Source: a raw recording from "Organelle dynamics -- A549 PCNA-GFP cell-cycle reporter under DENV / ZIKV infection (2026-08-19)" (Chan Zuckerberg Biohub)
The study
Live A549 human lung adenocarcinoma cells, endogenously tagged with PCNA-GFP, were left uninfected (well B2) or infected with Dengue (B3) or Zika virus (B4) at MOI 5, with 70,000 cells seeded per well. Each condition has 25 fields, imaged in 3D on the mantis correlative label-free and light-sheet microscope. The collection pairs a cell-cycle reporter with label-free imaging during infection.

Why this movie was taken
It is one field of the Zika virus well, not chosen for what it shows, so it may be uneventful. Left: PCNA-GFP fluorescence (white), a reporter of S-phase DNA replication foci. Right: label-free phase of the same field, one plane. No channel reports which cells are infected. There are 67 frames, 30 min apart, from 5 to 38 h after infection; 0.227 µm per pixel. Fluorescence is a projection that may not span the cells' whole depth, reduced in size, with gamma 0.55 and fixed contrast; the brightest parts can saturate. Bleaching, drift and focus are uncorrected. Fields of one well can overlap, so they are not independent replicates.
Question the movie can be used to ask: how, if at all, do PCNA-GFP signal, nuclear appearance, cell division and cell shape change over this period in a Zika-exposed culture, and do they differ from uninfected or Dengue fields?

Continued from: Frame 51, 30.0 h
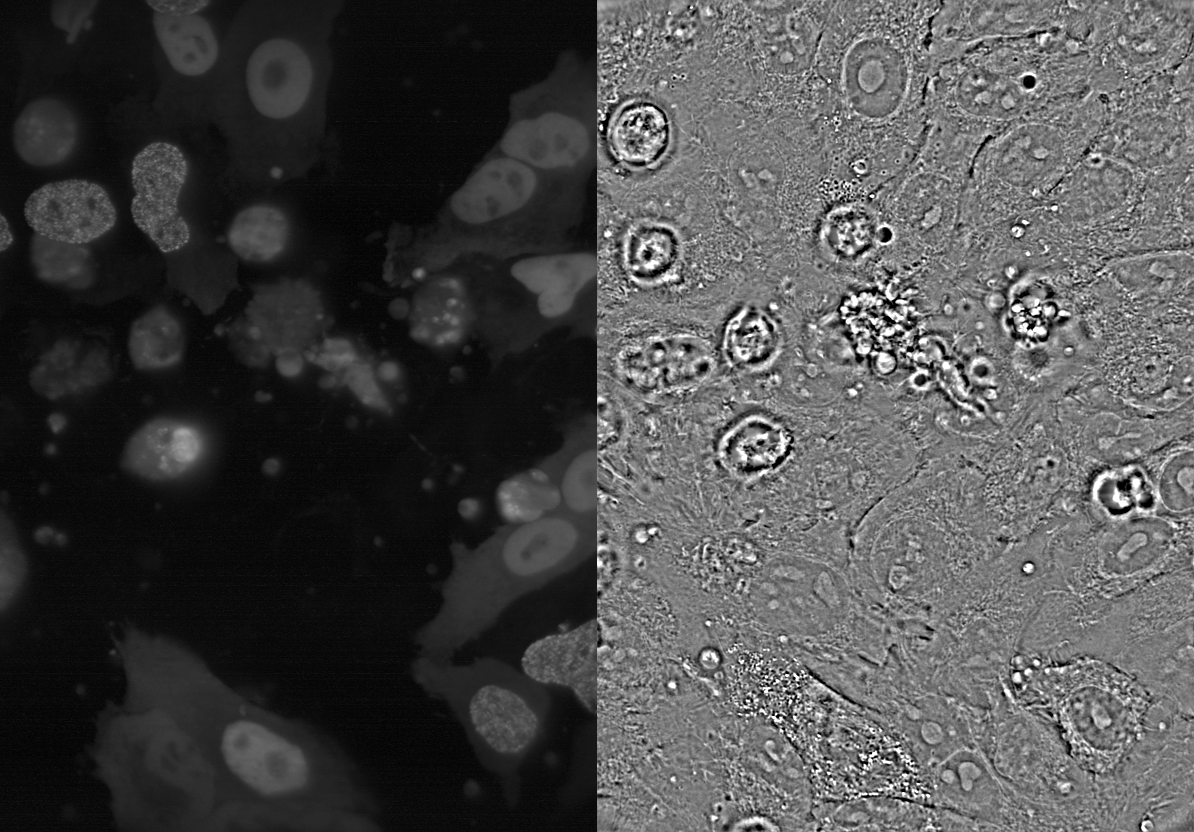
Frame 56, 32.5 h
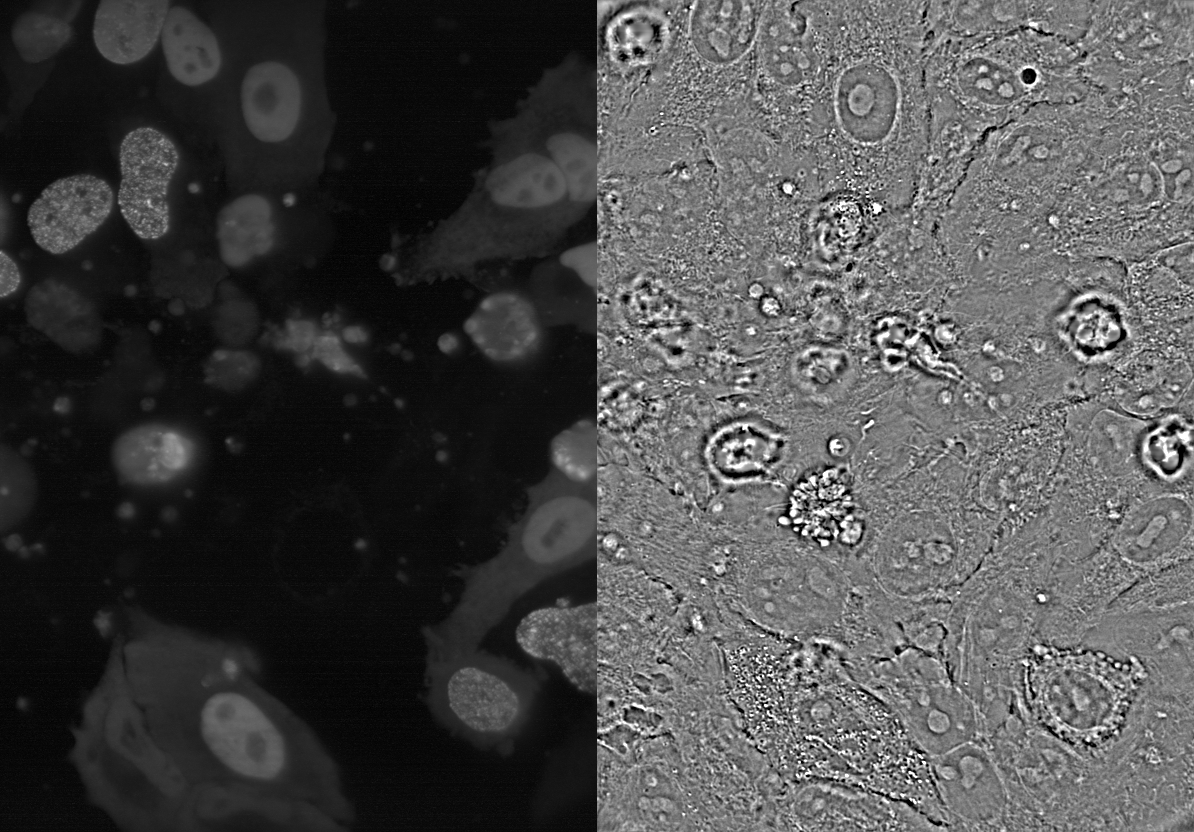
Death spreads to another unlabelled cell, while older corpses lose their blebs and the surviving S-phase cells keep copying DNA. In the centre, a cell without detectable GFP goes from flat to widely blebbed by 32.0 h and is a compact, refractile cluster by 32.5 h, a speed and form that favour apoptosis. Death is therefore not confined to cells with visible PCNA-GFP.

The remains of the badly divided cell break into strands and lumps at 30.5–31.0 h, then become smooth balls by 31.5–32.0 h whose PCNA fades, consistent with swelling and leakage through failing membranes. The S-phase cell that collapsed at 27.5 h rounds and smooths only by about 32 h, so the 1.5 h delay I gave is not fixed.

The waisted nucleus, in S since 22.0 h, has more uneven foci, possibly later S. The lower-right nucleus also retains foci although its cell margin is now densely beaded, so it is probably stressed but not yet collapsed. No labelled cell enters mitosis, but an unlabelled cell beside an upper corpse loses its nuclear outline, retracts at 30.5–31.0 h and is flat again by 31.5 h, so it probably divides. Infection status remains unknown.

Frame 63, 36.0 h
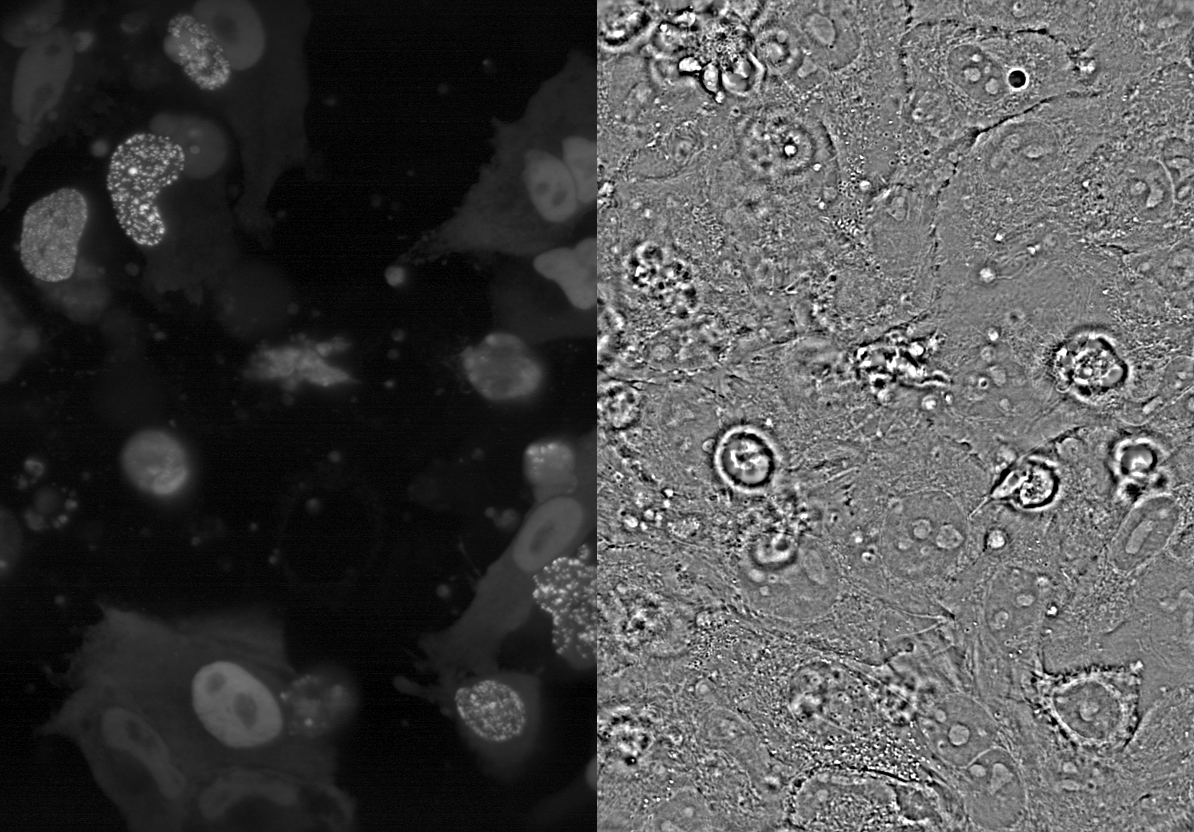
The cells still replicating DNA move deeper into S phase while others around them die. In the waisted nucleus, PCNA gathers into fewer, brighter, separated foci from about 35.5 h, as expected when late-replicating heterochromatin is copied. It has been in S for about 14 h, longer than the abutting pair's roughly 12 h. The lower-right nucleus coarsens similarly by 36.0 h, about 12 h after entry, although its cell is contracting, and the large lobed right-edge nucleus does so from about 34.0 h. Stress has therefore not halted these programmes, though it may slow them.

A smooth upper nucleus is focal by 34.5 h, probably entering S, though its small size and bright foci could also signal damage. Beside it, a large smooth nucleus disappears by 35.0 h as its cell becomes a blebbed cluster. A central-right cell without clear GFP has collapsed by 34.5 h and its remains are rounded by 36.0 h, close to the delay of some earlier corpses. I see no clear mitosis here, and infection status remains unknown.

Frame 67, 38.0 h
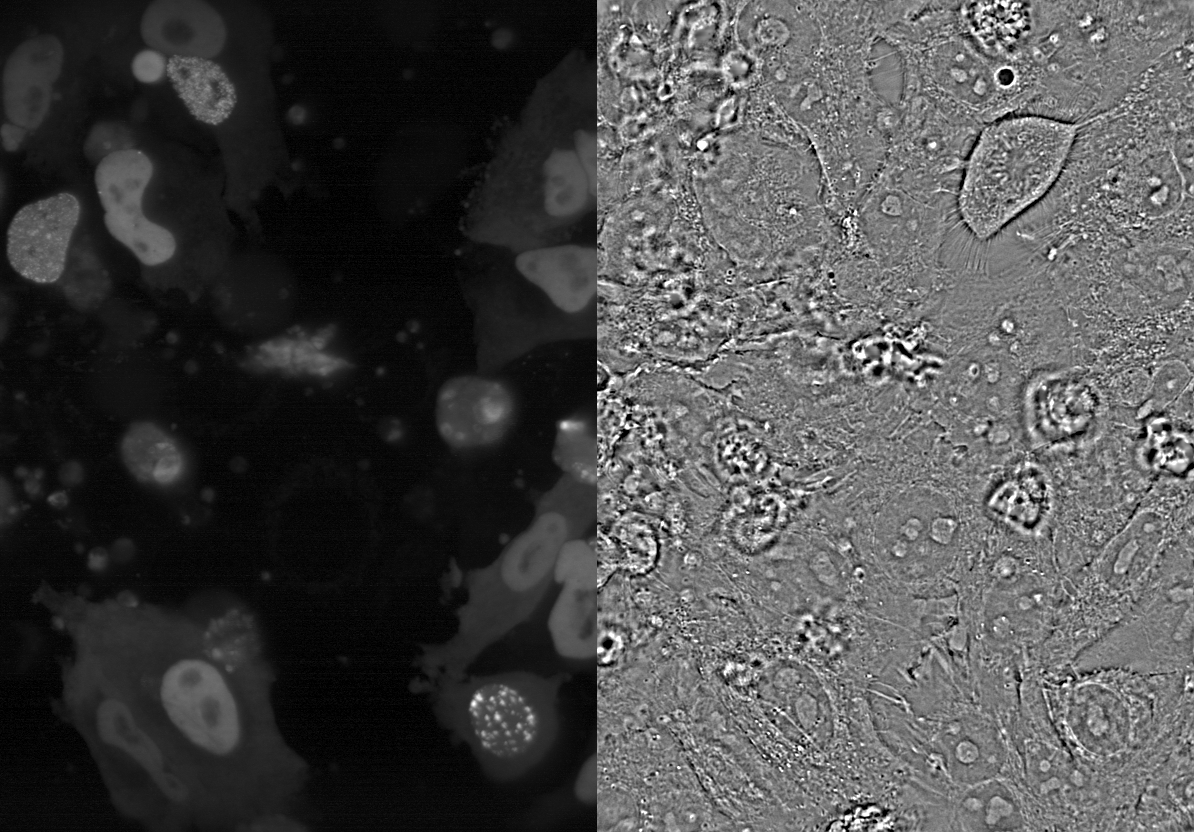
Two long-replicating cells finish copying their DNA, while others die around them. In the waisted nucleus, PCNA gathers into a few large clusters by 37.0 h and is almost entirely diffuse by 37.5 h, as expected when the last heterochromatin is copied and the clamps unload. Its S phase lasted about 15.5 h. The lobed right-edge nucleus does the same, leaving only a few foci at 37.5 h. Both nuclei stay intact at 38.0 h, favouring G2 entry over the collapse that followed PCNA loss in some earlier cells. The lower-right nucleus reaches a late-S pattern of fewer, larger foci, about 14 h after entry; its contracted cell has not collapsed.

A cell with faint PCNA at the lower edge becomes a blebbed cluster by 37.5 h, as does an apparently unlabelled one at the top edge. Another unlabelled cell loses its nucleoli by 37.5 h and at 38.0 h is retracted on fibres without a nuclear outline. That matches the unlabelled cells that divided earlier, so mitotic entry is likelier than death. One at the left edge also retracts and rounds at 37.0–37.5 h, with an unclear outcome. Replication, and probably division, can thus continue amid heavy death, but whether Zika causes that death or slows S phase needs infection labels.

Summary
A549 cells load PCNA onto DNA in S phase, disperse it through the cell when the nuclear envelope breaks down, and re-import it into G1 nuclei after division. The cells cycled out of step in a nearly continuous sheet at 5 h. Many entered or finished S phase, PCNA passing from fine foci to fewer, larger clusters and then diffuse signal. Labelled cells entered mitosis from about 6 to 25 h, and unlabelled ones still divided at 29 h and probably 31 h. The first probable apoptosis came at 13 h, when a cell collapsed into a blebbed body. Neighbouring deaths clustered around 20 h, and death continued to 38 h in cells with and without visible GFP. Many corpses later became smooth balls with dim PCNA, probably swelling as their membranes failed. Surviving cells still replicated: the waisted nucleus entered S at 22 h and finished at about 37.5 h.

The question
Partly answered. Within this field, PCNA foci still form and progress through S phase (13, 22 and 38 h), and division becomes rarer but does not stop: the last labelled mitotic entry is at 25.0 h, an unlabelled cell shows separating chromosome-like bands at 29.0 h, and another is probably entering mitosis at 38 h. Cells change from flat (5 h) to blebbed clusters and smooth balls (22, 27.5 and 38 h), and some nuclei become lobed or fragmented. Dying, refractile material covers about 4% of this field at 5 h and 10–14% after 26 h. A second Zika field rises from 3 to 15%, and one Dengue field from about 4 to 7–11%. Three uninfected fields stay below 3%, with dividing cells and S-phase nuclei to the end. The uninfected fields are sparser and less granular from the start, and each condition is one well, so crowding, light and well effects are not separated from infection. The cause of death remains unassigned.

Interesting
1. How PCNA foci were lost went with the cell's fate. The abutting pair (17–17.5 h), the lower-left nucleus (20 h), the round right-hand nucleus (26 h) and the upper-left nucleus (28.5 h) lost their foci without forming large late-S clusters, and all died, at once or within about 3 h. Of eleven nuclei that passed through large clusters, seven entered mitosis, three stayed intact while in view and one died about 2.5 h later. Replication may abort in failing cells. Confidence is moderate for the association, low for the mechanism. EdU pulses with caspase and γH2AX reporters would test it.

2. Several labelled divisions ended badly. The 6 h mitosis left a nucleus-free part that died by 16 h, both daughters of the 21.5 h mitosis died by 24.5 h, and the 25 h exit left multiple nuclei and died by 29 h; others, at 12, 13.5, 14.5 and 25 h, gave re-formed nuclei. Zika adds centriolar foci and misplaces spindles in HeLa and other cells [PMC5303270], but an error at 6 h is very early and A549 cells can err spontaneously. Confidence is moderate for faulty division, low for a viral cause. Chromosome and centrosome labels plus viral-antigen staining, compared with B2, would test it.

3. Death began earlier than reported for Zika in A549 cells, where an epidemic strain gave no detectable apoptosis at 24 h, though an African strain killed about 10% of infected cells by then [PMC6912272]. The high dose, the strain, light or dying bystanders could explain deaths at 13–20 h. Confidence is high for the timing, low for the cause. Caspase and viral-antigen labels, with an unilluminated control, would test it. S phase may also lengthen, but early cells already ranged from about 12 to over 14 h, against 15.5 h in the waisted nucleus, so that evidence is weak.

